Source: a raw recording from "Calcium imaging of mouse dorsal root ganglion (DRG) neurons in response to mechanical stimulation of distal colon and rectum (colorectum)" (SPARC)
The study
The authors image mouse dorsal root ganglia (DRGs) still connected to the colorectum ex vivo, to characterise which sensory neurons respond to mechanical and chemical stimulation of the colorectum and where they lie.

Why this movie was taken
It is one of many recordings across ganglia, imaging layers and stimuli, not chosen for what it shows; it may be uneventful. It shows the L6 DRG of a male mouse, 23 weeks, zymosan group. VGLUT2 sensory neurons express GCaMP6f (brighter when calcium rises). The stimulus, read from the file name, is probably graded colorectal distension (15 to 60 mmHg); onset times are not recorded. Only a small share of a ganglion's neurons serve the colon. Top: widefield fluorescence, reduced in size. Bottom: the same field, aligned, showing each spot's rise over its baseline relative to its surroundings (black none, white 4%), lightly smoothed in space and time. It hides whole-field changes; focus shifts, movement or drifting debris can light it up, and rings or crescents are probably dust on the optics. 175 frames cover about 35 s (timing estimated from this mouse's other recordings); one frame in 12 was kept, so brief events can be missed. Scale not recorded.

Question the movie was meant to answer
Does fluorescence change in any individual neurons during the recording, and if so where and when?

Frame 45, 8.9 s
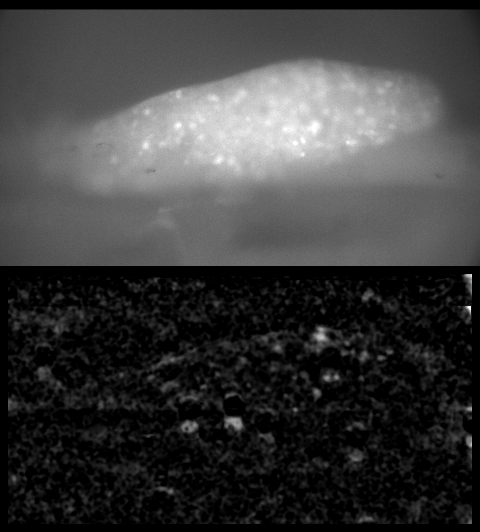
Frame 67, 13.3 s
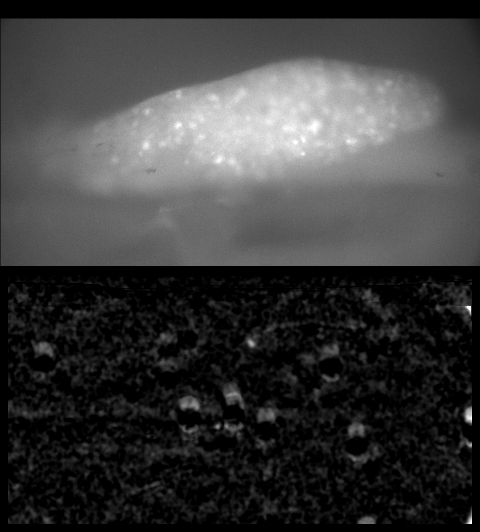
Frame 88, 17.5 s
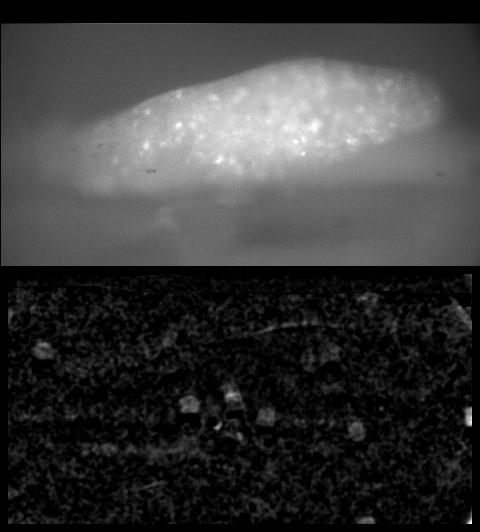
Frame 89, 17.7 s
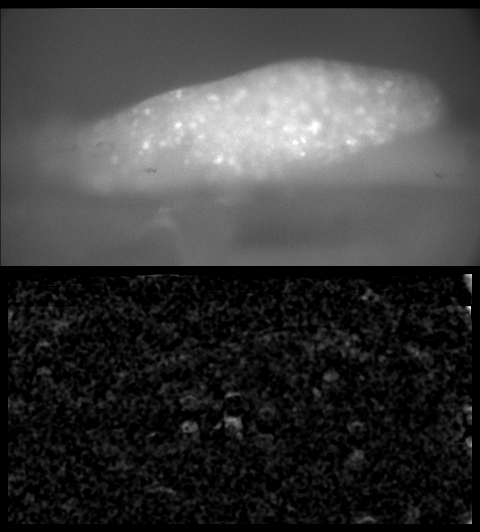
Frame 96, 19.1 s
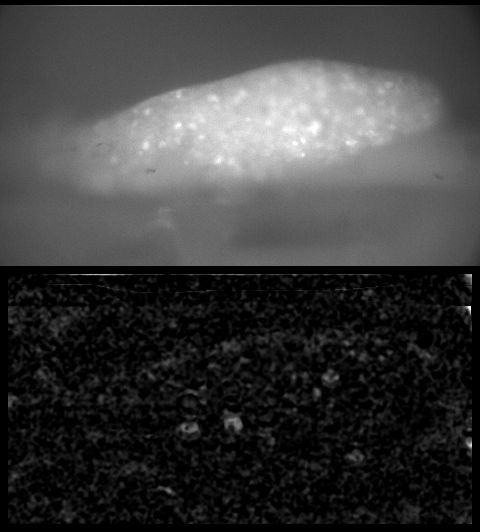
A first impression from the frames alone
One neuron signals in all four pulls, each time about 1.0 to 1.4 s after the pull starts. Frames: a compact spot at one fixed place on the realigned tissue first brightens near 7.6, 13.7, 20.5 (faint) and 27.0 s. The pulls begin near 6.2, 12.7, 19.2 and 25.6 s. It is dark before the first pull and in the rests, and it falls while displacement is steady. Pulls three and four displace the ganglion equally, yet the spot is faint in one and clear in the other, so position alone does not set it. Established: low-threshold colorectal afferents can respond at every distension step. Inference: this is a stretch-driven afferent, but the similar delay at each step is long for conduction. It would suit slow wall loading, a muscle response to stretch, or a build-up of spikes before somatic calcium is visible. Its strongest signal is in the second pull, so it does not encode intensity simply.

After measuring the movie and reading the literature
Gut-stretch neuron answers repeated distensions inconsistently
One sensory neuron at the ganglion's edge signals during all four probable gut stretches here and in 10 of 12 stretches over three recordings, but without a fixed delay, and the bright spot first reported in the first stretch was a different neuron.

What cannot be tested comes first: there is no pressure record, tracer or drug, so the stimulus, the colonic target and the mechanism are inferred. Pulls are read from displacement, starting near frames 32, 64, 97 and 129.

The first reader described one margin neuron lighting up in every pull. There are two. The bright spot of pull 1 is cell A, which peaks at frame 40 and does not repeat. The spot of pulls 2-4 is cell B, 27 px away, while residual alignment error is below 1 px. The headline survives by another route: B also has weak compact transients in pull 1 (frames 39, 49-50, 56), so it signals in 4 of 4 pulls. Within-pull excursions as large as B's occur in 5, 0, 0 and 0 of 300 edge-matched controls. Rise from before the pull is a worse test here, because movement alone moves controls, and B fails it in pulls 1 and 3.

B is one site across recordings. Event centroids in four movies agree to about 1 px. Over three distension recordings it is active in 10 of 12 pulls. It answers one of two shear recordings. Not everything is stimulus-locked: it fires once before any pull in Lyr1_1d and after the displacement falls in Lyr2 shear.

The 'similar delay' is not supported. Peaks here lag by 1.0-1.4 s, but only 4 of 9 measurable onsets across recordings fall in that range; the full range is 0.2-1.4 s. Transients near the size and width of single spikes suggest a few spikes becoming visible, which is an inference.

The remaining lead is inconsistency. In Lyr1_2d, B rises 7% in pull 1, fades during pull 2 and is silent in pulls 3-4 with focus unchanged. In Lyr1_1d it is weak in pulls 1-2 and strong in 3-4. That is one neuron, one mouse and one run per pattern, and the stimulus may have differed.

Processing: realignment could create edge signals and the local ring could shift baselines; matched controls argue against either making B. Keeping one frame in 12 limits latency to 0.2 s and could hide very brief events, but could not create spots at one site. It could hardly hide a sustained response in the silent pulls. Smoothing affects the display panel; traces came from the upper panel.

PMC7991386 already defines afferents answering all four steps, so B is a new case of a known kind. Neither it nor PMC6513768, in the parts read, compares repeated runs in a neuron.

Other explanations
1. Motion, focus or edge artefact at B: about 4%. For: it lies about 10 px inside the margin, and whole-pull rise is confounded here. Against: within-pull excursion beats controls; in Lyr1_2d B reaches +7% and then falls to zero with focus unchanged (correlation 0.986-0.993).

2. Fixed-latency response (slow wall loading or muscle contraction): about 8%. For: peak lags of 1.0-1.4 s here; muscular afferents respond to contraction. Against: onset lags over three recordings are 1.2, 0.6, 1.0; 0.2, 1.0; 0.8, 1.4, 0.4, 0.4 s. Extra peaks at frames 50, 56 and 75 could be contractions, but muscle was not recorded.

3. Spontaneous firing coinciding with pulls: about 8%. For: 3 of 175 shifts match; firing outside stimuli at Lyr1_1d frames 3-5 and Lyr2 shear frame 162. Against: 10 of 12 pulls, and sustained responses in Lyr1_1d pulls 3-4 and Lyr1_2d pull 1.

4. Different cells at one x,y in different planes: about 5%. For: plane similarity is lowest for Lyr1_1d (0.81 overall, 0.85 locally). Against: centroids agree to about 1 px and spot sizes are alike.

5. One cell including the frame-38 spot, as first reported: rejected, 27 px apart.

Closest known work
Nearest: PMC7991386 (opened). Same: preparation, indicator, stimuli, and a class responding to all four steps. Different: no latency and no within-neuron comparison of repeated runs in the parts read.

PMC6513768 (opened in part): 791 lumbosacral colorectal afferents; L6 has 34% low-threshold muscular and 18.4% muscular-mucosal. It says firing at threshold is a few spikes over seconds, which would explain sparse transients. No within-neuron repeat comparison in the parts read.

PMC6288476 (review, passages opened): muscular and muscular-mucosal afferents respond to low distension and contraction; pelvic muscular afferents adapt slowly to maintained distension.

What is left as new: in 1 neuron, silence in the last two steps of 1 of 3 runs.

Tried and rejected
Counting transients over the whole ganglion here was useless: 175 positive against 180 negative, driven by movement frames. In Lyr1_2d, with less motion, the strongest event was B, so the detector finds a visible case. Cell A in Lyr1_1d and Lyr1_2d steps with displacement, so stretch cannot be told from position. Focus loss as the cause of B's silence in Lyr1_2d was tested and not supported. My earlier statements that B is dark before every stimulus, and answers mainly steps 3-4 in Lyr1_1d, were wrong or too strong: it fires at frames 3-5 there, and pulls 1-2 both beat all 300 controls on within-pull excursion. Movies from other ganglia and mice were not opened because they cannot contain this cell. In this movie local contrast falls to about 82% in pulls 3-4, so amplitudes across its pulls are not comparable.

